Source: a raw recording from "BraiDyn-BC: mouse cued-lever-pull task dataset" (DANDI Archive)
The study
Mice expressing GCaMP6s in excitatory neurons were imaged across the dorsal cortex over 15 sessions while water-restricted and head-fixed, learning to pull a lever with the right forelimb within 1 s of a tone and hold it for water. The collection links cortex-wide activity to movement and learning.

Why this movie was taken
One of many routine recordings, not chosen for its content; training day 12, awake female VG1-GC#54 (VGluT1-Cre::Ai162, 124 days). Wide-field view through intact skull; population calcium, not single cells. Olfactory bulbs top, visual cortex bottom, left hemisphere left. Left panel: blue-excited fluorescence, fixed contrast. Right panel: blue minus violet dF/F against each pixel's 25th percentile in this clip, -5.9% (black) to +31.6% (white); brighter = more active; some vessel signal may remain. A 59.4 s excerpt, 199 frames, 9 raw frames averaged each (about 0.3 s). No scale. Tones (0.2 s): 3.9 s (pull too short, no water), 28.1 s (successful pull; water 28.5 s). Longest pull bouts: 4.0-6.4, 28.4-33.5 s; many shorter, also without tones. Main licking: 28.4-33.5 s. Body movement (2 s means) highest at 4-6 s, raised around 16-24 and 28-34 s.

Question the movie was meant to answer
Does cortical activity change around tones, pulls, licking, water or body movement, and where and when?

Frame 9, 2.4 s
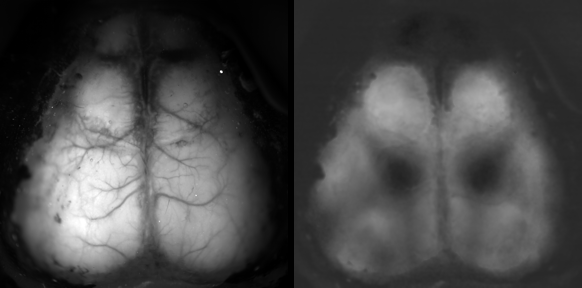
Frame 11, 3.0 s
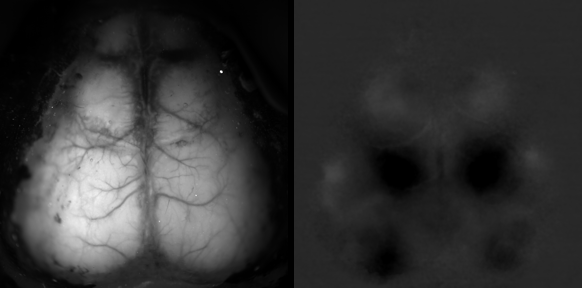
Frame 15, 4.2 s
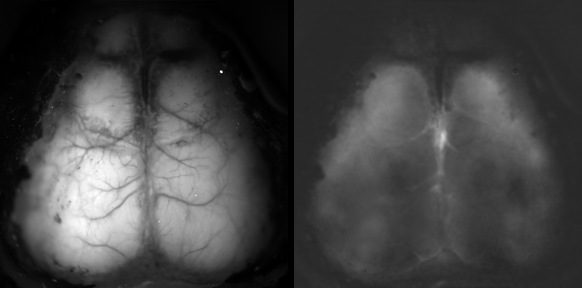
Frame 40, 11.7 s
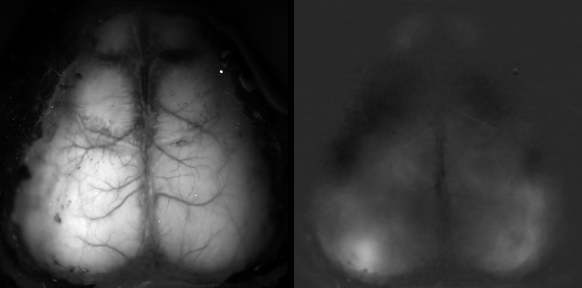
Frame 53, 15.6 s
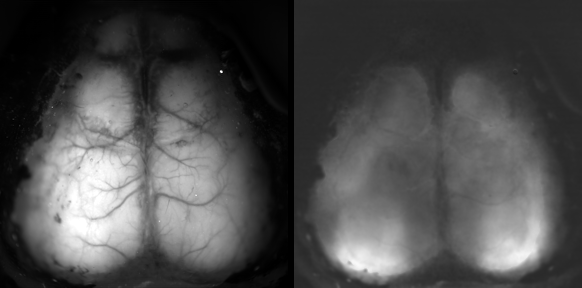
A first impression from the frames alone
Discrete paired body-map patches drop out of otherwise active cortex, then become the most active region during movement. The frames show two compact, mirrored patches that stay low while frontal, lateral and midline cortex light up (2.4, 49.2, 56.1 s). The same territory is strongly active with pulls (20.1, 30.3, 32.7 s). At 2.4 and 56.1 s the patches rise a little with the burst but stay well below their surroundings, so they look like regional holes in a shared event. Loss of limb input during stillness is the simplest explanation. Active gating of body-map cortex while the mouse holds still or prepares is the more interesting guess. Patch size also varies: small discs at 54.3 s, large blobs at 3.3 s, which suggests graded recruitment within the map.

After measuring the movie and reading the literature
Likely limb-touch cortex quietens when mice move less
Two mirrored spots on the mouse brain surface, probably limb and trunk touch areas, brighten when the body moves and were darker than their neighbours in 28 brief episodes across five of six movies, 23 of them during below-average movement.

The mouse's dorsal cortex contains a mirrored pair of parietal patches, probably limb and trunk somatosensory cortex by position, whose activity relative to neighbouring cortex rises and falls with body movement. What drives the fall was not tested: there was no atlas, limb video, raw violet channel or inhibitory-cell recording.

The holes are real. At 2.4, 49.2 and 56.1 s both patches lie well below frontal, lateral or midline cortex, and at 32.7 s the left patch is the brightest region measured. Across six movies I counted 28 hole epochs, in five movies; the sixth had none. In 26 of 28 the blue fluorescence alone shows a clear deficit, and the main clip shifts by no more than 0.15 px.

Processing does shape the picture. Zero is each pixel's 25th percentile in an active clip, which deepens the lows, and black clipping prevents any claim about patch size. Averaging nine raw frames and slow GCaMP6s decay blur timing. None of these would by itself produce a mirrored, local deficit that repeats across mice, but a slow vascular share remains possible.

The patches do not behave alike in every burst. Before the hole peak they rise a median 0.39 of their neighbours' rise: nearly fully in 8 of 28 epochs, partly in 11, hardly or not at all in 9.

Movement is the best single explanation. Contrast correlates with two-second body movement in six of six movies from four mice, including an untrained resting mouse (r = 0.45-0.84; one session is weak, with 3 of 29 shifted controls as high), and 23 of 28 holes fall in below-average movement. Against it, five holes do not, 30-64% of contrast variance is unexplained, and frontal cortex follows movement even more closely in two sessions.

Active gating is possible but unproven. Before self-initiated pulls, contrast is lower than at matched times in 11 of 16 comparisons and not in five, and holes are not significantly timed to pulls in any of five movies. Dips precede 8 of 17 tones, but tones follow an interval that pulls extend, so they select quiet moments.

The nearest paper I opened, PMC9671502, already reports limb cortex as most informative about coming lever pulls, with decreasing movement and a negative phase beforehand. Limb cortex is also known to separate rest from running and to depolarise with running. The source paper reports pull-related somatosensory activity, not these holes, in the passages read. What is left as new is the single-event picture: a new case of a known kind.

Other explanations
1. Active gating or pre-movement suppression (about 10%, in addition).
For: contrast reaches a low 0.3-0.9 s before isolated pulls in 4 of 5 task movies. With tone-triggered pulls excluded and time since last pull matched, contrast is lower before pulls in 11 of 16 comparisons. Nine epochs show non-participation.
Against: the other 5 of 16 go the other way; VG1-GC#116 shows none (0 of 2); three of the 11 come from the resting mouse when movement is also lower; frames are few and not independent. Holes are not significantly timed to pulls in 0 of 5 movies tested at p < 0.05 (p = 0.63, 0.07, 0.05 [0.053], 0.14, 0.15). The strongest pre-pull lows in both later sessions of this mouse precede tone-triggered pulls (-4.3 and -4.9), where the task selects quiet.

2. Tone anticipation. For: contrast was -5 to -9 before 8 of 17 tones. Against: 9 of 17 had no such dip, and tones come only after a 3-4 s interval that any pull extends.

3. Haemodynamics. Against: 26 of 28 holes are present in blue alone. A vascular contribution to blue is not excluded, because no raw violet channel is in the clip and regression correction could not be run.

4. Display or baseline. Partly true: it deepens the lows but does not create them.

5. Drift or focus. Rejected for the main clip: 0.15 px or less.

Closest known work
Nearest: PMC9671502 (opened by passages). Same: wide-field calcium imaging in head-fixed lever-pulling mice; limb somatosensory cortex generally most informative about upcoming pulls; body movement tends to decrease before pulls; a single negative phase starting about 5 s before self-initiated pulls after lockout. Differs: averages and decoding in an uncued task. Left as new: only the single-event picture of paired holes while neighbours are active, and their link to low movement in this dataset.

PMC10986998 (opened). Same: forelimb/hindlimb S1 best separates run from rest (AUC 0.966). Differs: treadmill, decoder importance.

PMC5883328 (opened by passages). Same: a limb sensorimotor region depolarises with running, unlike barrel cortex. Differs: voltage sensor, running.

PMC8285666 (opened by passages). Same kind as the gating rival: active suppression of orofacial sensorimotor cortex while adjacent secondary motor cortex rises. Differs: orofacial area, whisker-cued delayed licking.

PMC10120783 and PMC12871110 (opened by passages): no such hole in those passages.

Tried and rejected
- Drift: 0.15 px or less.
- Violet subtraction as sole cause: 26 of 28 holes also in blue.
- Pure baseline effect: holes shrink but remain.
- My own first idea that the holes are mostly an inherited low: narrowed, since only 8 of 28 show near-full participation in the burst.
- Cue-specific drop: confounded by the no-pull interval.
- Holes timed to pulls: not significant.
- Graded patch size at 3.3 s: untestable, clipped.
- Not runnable: atlas registration, regression-based blood correction, limb video, inhibitory recording.
- A check crashed after the main movie and was rerun as; a check (search) was refused.

